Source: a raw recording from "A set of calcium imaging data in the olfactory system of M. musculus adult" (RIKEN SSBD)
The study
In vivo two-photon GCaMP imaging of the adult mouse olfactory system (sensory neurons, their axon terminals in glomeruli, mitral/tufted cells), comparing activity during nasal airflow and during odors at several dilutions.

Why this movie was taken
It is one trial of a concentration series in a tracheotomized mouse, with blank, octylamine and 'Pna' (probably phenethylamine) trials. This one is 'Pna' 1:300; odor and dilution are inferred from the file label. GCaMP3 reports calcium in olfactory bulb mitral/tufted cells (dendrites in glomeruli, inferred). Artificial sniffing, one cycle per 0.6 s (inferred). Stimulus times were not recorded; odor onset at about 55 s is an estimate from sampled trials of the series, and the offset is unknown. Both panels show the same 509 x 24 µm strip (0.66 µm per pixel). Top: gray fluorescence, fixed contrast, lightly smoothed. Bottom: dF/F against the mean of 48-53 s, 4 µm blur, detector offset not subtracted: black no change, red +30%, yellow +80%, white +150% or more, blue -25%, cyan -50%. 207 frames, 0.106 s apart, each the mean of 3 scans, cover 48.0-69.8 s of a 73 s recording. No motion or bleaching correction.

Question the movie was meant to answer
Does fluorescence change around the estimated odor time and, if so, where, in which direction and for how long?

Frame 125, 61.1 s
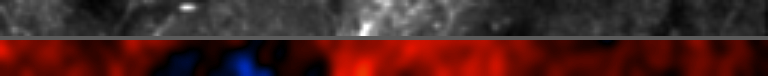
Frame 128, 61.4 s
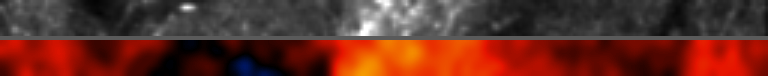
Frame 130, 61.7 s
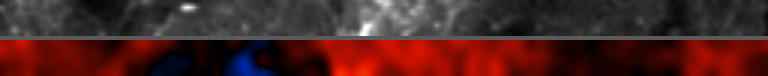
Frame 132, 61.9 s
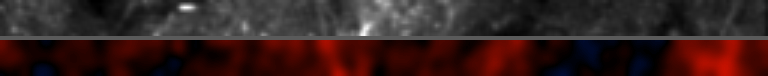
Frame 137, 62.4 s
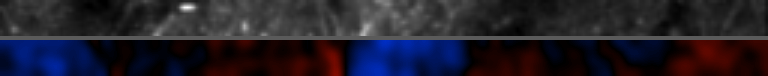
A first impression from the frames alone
Offset-timed burst that persists, and locally rebrightens, while the main response collapses. These dendrites are only weakly active through the odor, jump at 61.4 s, dim at 61.7 s, then part of the group brightens again at 61.9 s, when the middle has lost most of its response. The close-up shows the second brightening more clearly than the regional average in the notes, which calls it a hold. This looks like one or two sniff-timed volleys at the moment odor appears to end. The notes report the burst at the same time in other odor trials and only weakly in the blank. It might be a true off response, release from inhibition, or a trace of another odor carried in when the stream switches; the last is plausible because octylamine drives this region.

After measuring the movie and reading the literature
One-sniff flare as the odor is switched off
In one mouse, a patch of smell-processing dendrites that barely responded to a phenethylamine-type odor flared for about one sniff as the odor stopped, in 3 of 3 such trials; the air-stream switch may itself be the cause, because a no-odor trial shows smaller flares at the same switching times.

What decides the cause cannot be tested here: there is no valve, flow or concentration trace, and odor duration never varies. What follows rests on five trials from one mouse and one glomerulus.

The strip crosses several glomeruli containing mitral/tufted dendrites. Left and middle glomeruli respond strongly to 'Pna' from about 55.3 to 61.5 s. The patch beyond the dark gap responds weakly (+0.25) but reaches about +5 with octylamine.

The burst is seen in 3 of 3 Pna trials. In this movie the patch rises 0.49 within one sniff, against 0.16 +/- 0.04 at baseline; in all three it is the largest of 33 sniffs. It ends at the glomerulus border. Averaging three scans, smoothing and the dF/F display cannot easily have made it: it survives other baselines and offset subtraction, appears in both halves of the strip, and comes without motion or saturation. Averaging could blur its exact onset by about 0.1 s.

The 'rebrightening' is not supported: in 0 of 3 Pna trials does the second rise exceed ordinary sniff ripple. Decay is slower than after octylamine, so slight extra drive is possible. The burst begins 3-5 frames before the middle's sniff average halves. In this movie the middle still responds normally in that sniff, but in the other two it is already reduced, and the patch before the gap has lost most of its response in all three. Release from inhibition is therefore not excluded.

The best clue is the blank. This glomerulus brightens at both switch times without labelled odor: 0.40 at switch-on and 0.29 at switch-off, against at most 0.27 in 22 quiet sniffs; the middle also runs high throughout. In the octylamine trial the left and middle glomeruli flare at the same switch-off. I infer that switching disturbs the air stream, by flow or residual odor, and excites sensitive glomeruli (about 60%). Against this, the blank's switch-off event is small and from one trial, Pna trials show no switch-on blip, and the burst does not shrink over the series as octylamine carry-over would predict. A true off response remains possible (about 27%).

The nearest opened paper, PMC3578271, reports OFF responses in 2% of 91 responding glomerular regions, with the duration control missing here. PMC6397952 describes decrement-sensitive mitral/tufted cells with flows matched against switching transients. The likely source paper could not be read. What remains new is only the single-sniff timing of an ordinary offset event.

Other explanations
(1) True off response of this glomerulus, about 27%. For: 3 of 3 Pna trials, larger than in the blank; off responses are known. Against: smaller events at both switches in the blank; odor duration never varies.
(2) Release from inhibition, about 10% (counted inside 1). For: in 2 of 3 Pna trials the middle, and in 3 of 3 the pre-gap patch (0.12, 0.01, 0.15 vs 0.35-0.37), have already lost drive in the burst sniff. Against: in this movie the middle's rise is normal; the post-gap patch was above baseline during odor.
(3) Trace octylamine in shared lines, about 20% (counted inside the best explanation). For: octylamine drives this glomerulus to +5, so a trace would do. The map matches octylamine's at r 0.96-0.97 over x 560-764, but that mainly reflects the border; within the glomerulus r is 0.62, 0.58, 0.27, no better than its own odor map in Pna300 (0.65). Against: no decline over the series. In the octylamine trial the off-flare does not follow the Pna300 map (r -0.13) and resembles its own onset map (r 0.74).
(4) Falling concentration crossing the best range of a non-monotonic glomerulus, about 10%, untested. For: the octylamine trial's off-flare resembles its onset map. Against: equal bursts at three nominal dilutions and no switch-on burst in Pna trials.
(5) Imaging, motion or processing artefact, under 3%.

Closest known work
Nearest: PMC3578271 (opened): two-photon calcium imaging in mouse; 3% of responding juxtaglomerular cells and 2% of 91 responding glomerular regions had OFF responses, and varying duration showed they follow offset. Same: offset-timed glomerular transient. Differs: bulk-loaded dyes, not sniff-resolved, and it has the duration control missing here. Left as new: only that the event is resolved to a single artificial sniff in one glomerulus.
PMC6397952 (opened): some M/T cells respond to concentration decrements between sniffs; flows matched to limit switching transients and concentration checked by PID. Differs: spikes, awake, verified stimulus.
PMC4219419 (opened): mitral cells occasionally show off-responses. Differs: not sniff-resolved at glomeruli.
PMC11908152 (opened): non-monotonic M/T glomeruli; the passage returned does not deal with offset.
PMC8059884 (opened): suppression and slow decay of glutamate signals; no off burst in the passages read.
PMC7378796 (opened): sniff locking of OSN and M/T signals, supporting the ripple reading.
PMC8127944 (opened): plume tracking; onset and offset excluded from its analysis.

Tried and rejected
Motion, duplicated frames, saturation: rejected (the first shift script failed in a check and was rerun). Baseline choice, gamma and offset: burst survives.
Disturbed sniff clock: period stays about 0.598 s and the middle's peak phase shifts by at most about 0.3 frame after odor.
Second pulse as a separate event: rejected in 3 of 3 Pna trials.
Spatial map as a test for octylamine trace: not decisive.
Blank pre-gap flare as evidence: weakened, quiet sniffs reach 0.32.
My first statement that the middle still responds normally: holds in 1 of 3 Pna trials only.
Three searches for switching artefacts, contamination and airflow responses: no paper showing this artefact.
Not testable here: raw scans, Pna 1:900, other dilutions, other animals, valve and PID traces.

